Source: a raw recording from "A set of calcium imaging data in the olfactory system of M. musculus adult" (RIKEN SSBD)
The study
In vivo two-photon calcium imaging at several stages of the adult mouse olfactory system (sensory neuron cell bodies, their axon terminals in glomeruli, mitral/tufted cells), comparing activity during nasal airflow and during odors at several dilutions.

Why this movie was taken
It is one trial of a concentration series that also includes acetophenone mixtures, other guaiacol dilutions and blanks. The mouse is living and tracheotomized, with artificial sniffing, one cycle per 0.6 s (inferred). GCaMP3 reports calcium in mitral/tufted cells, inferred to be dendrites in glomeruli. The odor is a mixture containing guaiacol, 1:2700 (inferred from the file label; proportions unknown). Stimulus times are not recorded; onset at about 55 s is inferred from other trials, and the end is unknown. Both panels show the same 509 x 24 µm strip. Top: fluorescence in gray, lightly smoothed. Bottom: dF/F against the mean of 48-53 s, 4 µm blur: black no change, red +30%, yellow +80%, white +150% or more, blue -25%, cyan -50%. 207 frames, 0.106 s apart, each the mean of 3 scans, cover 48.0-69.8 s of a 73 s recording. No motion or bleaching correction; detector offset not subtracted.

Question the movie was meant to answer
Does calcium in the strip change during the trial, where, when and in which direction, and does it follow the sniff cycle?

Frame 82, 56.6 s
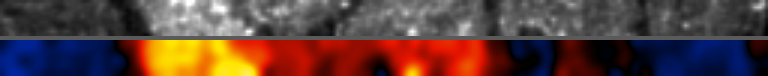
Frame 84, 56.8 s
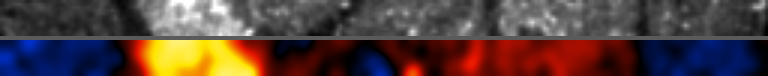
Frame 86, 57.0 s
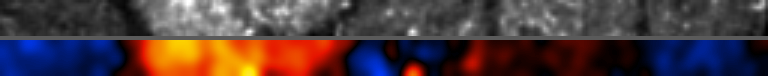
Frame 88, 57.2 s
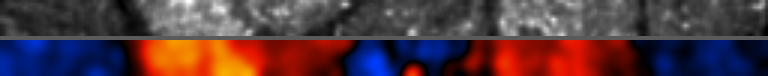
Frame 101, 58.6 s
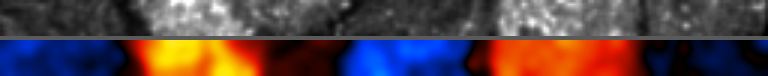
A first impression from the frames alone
The strongest first responder loses even its airflow rhythm for many sniffs while its neighbours keep pulsing. Seen: calcium in the fourth surges to about 120% above baseline within half a second of the first rise, collapses without a second peak, and stays 20-25% below baseline with no pulses until about 65 s, several seconds after neighbours lose their odor-period activity. Established: adaptation, depolarization block, receptor suppression or interglomerular inhibition can each cut mitral/tufted activity. Inference: because the airflow pulse is lost too, simple odor adaptation is not enough. Either the sensory axons of this glomerulus stop signalling or its dendrites are strongly clamped. Vessel dilation, acid quenching of GCaMP or a local focus change could deepen the negative offset, but would scale the pulses rather than abolish them. The notes report the same silence at 1:8100 and not in the blank.

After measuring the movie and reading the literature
Odor silences one glomerulus, even to air
In one mouse, one odor-processing unit in the brain's smell centre gave a single big burst when an odor arrived, then stopped following the air puffs that normally drive it, and stayed silent for seconds after its neighbours' odor responses had ended.

Limits first. This is one glomerulus in one mouse, with inferred stimulus times and no view of sensory axons. The cause is untested, and the one test of it that could be run came out against a simple version.

What is seen: before odor, G4 follows the artificial sniff with pulses of about 8% dF/F. At onset it surges once to +122% at 55.6 s and collapses. From 56.7 to 65.4 s, about 14 sniffs, it lies 22-24% below baseline with almost no sniff-frequency signal, then half recovers at 66.3 s. After-odor silence occurs in 4 of 4 odor trials and not in the one blank; silence during odor occurs in 3 of 4.

It is not made by the display or the averaging. Dimming would keep fractional pulse size; it falls from 0.177 to about 0.02. Three-scan averaging leaves about six frames per sniff, and neighbours show large pulses in the same frames. The dead zone ends at the glomerular borders without in-plane drift. Axial focus cannot be checked directly.

The first account needs narrowing. G1 also loses its rhythm during odor in 4 of 4 odor trials, but its pulses are back after odor end. G3 pauses for about 1 s in the traces. G4 is the strongest first-sniff responder in 3 of 4 trials. The argument that airflow loss rules out adaptation fails, because airflow responses in olfactory neurons need the same adenylyl cyclase cascade.

My leading reading (about 50%, inferred) is overdriven sensory neurons that then stay refractory. The large first surge, and G6 losing its pulses after the one trial that drove it strongly, favour it. Against it: first-sniff strength does not predict after-odor silence across 23 glomerulus-odor trials; G2 reaches 92-145% and keeps pulsing; G2 almost lacks pulses before odor in guaiacol 1:8100; and in acetophenone 1:2700 G4 regains pulses during odor, then loses them at odor end until about 67 s. Bulb inhibition (about 30%) and mixture antagonism (about 13%) stay open. The mixtures may share a component, so similarity across labels says little about ligand or dose.

The nearest paper opened, PMC7198493, shows burst then silence in OMP-deficient sensory neurons. What is left as new is a glomerulus-specific loss of airflow rhythm outlasting odor in mitral/tufted dendrites. The presumed source, Iwata et al. 2017, could not be read and may plot this trace in Figure 6 or S6. The decisive test is sensory-axon calcium in this glomerulus during the silence, with and without GABA receptor blockers.

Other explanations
1. Bulb inhibition, lateral or within the glomerulus; about 30%. For: below-baseline mitral/tufted suppression is published and survives GABA-B block; G1 looks like this in 4 of 4 odor trials; it does not need strength to predict silence. Against: G1 recovers soon after odor end, G4 seconds later, when G2 and G5 are falling in the main movie. Self-triggered inhibition remains possible.
2. Antagonism or inverse agonism by a slower mixture component; about 13%. For: stimuli are mixtures; antagonism in sensory neurons is widespread; it fits excitation then suppression. Against: similar silence at guaiacol 1:2700 and 1:8100 and with both labels; weak, since mixtures may share a fixed component.
3. After-hyperpolarization of mitral/tufted cells or depletion of sensory terminals; about 5%. Not separable here.
4. Artefact; under 2%. See scaling, drift, saturation and border tests.
5. Stopped artificial sniffing: excluded, neighbours pulse at 1.67 Hz in the same frames.

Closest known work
Nearest opened: PMC7198493 (passages read). Same: burst then seconds of silence; odor and air stimulation share the cAMP pathway. Differs: strong silencing was in OMP-knockout neurons or with a PDE inhibitor in OMP heterozygotes; sensory neurons, not mitral/tufted glomeruli; not glomerulus-selective.
- PMC4585128 (passages read). Habituated mitral/tufted glomerular responses traced to reduced sensory input. Differs: 30 s odor, responses reduced to about 70%, recovery over minutes; no airflow rhythm in the passages read.
- PMC8578712 (passages read). Artificial inhalation, adaptation and suppression. Differs: no lasting loss of clean-air rhythm in the passages read.
- PMC11908152 (passages read). Sensitive mitral/tufted glomeruli respond less at high concentration. Differs: said not to be rapid adaptation.
- PMC5890244 (passages read). The strongest ligand gives a stereotyped early transient across concentrations. Differs: first sniff only.
- PMC7335155 (passages read). Receptor-level antagonism; bears on the mixture rival.
- PMC13116878 (passages read). Airflow contributes to resting glomerular activity.
- Lecoq 2009, PMC6666444 (not open, not read). By title possibly the nearest precedent.

Left as new: in one glomerulus, full loss of the airflow rhythm that outlasts the odor by seconds while neighbours keep theirs. Not seen in the passages read.

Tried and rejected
- Test that came out against my reading: first-sniff strength does not predict after-odor silence (n 23).
- Uniform dimming: rejected by floor-subtracted pulse size.
- Noise or clipping: rejected by off-frequency amplitudes and by neighbours' pulses.
- 'All neighbours keep pulsing': rejected for G1, 4 of 4 odor trials.
- 'Always the strongest first responder': rejected, 3 of 4.
- Duration graded with guaiacol dilution: not seen, half recovery 66.3 s at both.
- Gray-panel dF/F (-47%) not used; its contrast floor is unknown, and the color panel gives -24%.
- Averaging 3 scans to 0.106 s leaves about 5.7 frames per sniff, so it cannot erase the pulses in G4 alone. The dF/F reference (48-53 s) sets the size of the negative offset but cannot remove a rhythm. The excerpt ends at 69.8 s, so later behaviour is unknown.
- Cannot be run here: sensory-axon imaging, GABA block, a calcium-insensitive channel, axial focus, second mouse.
- Checks failed or stopped partway and were redone; a tenth search was refused.

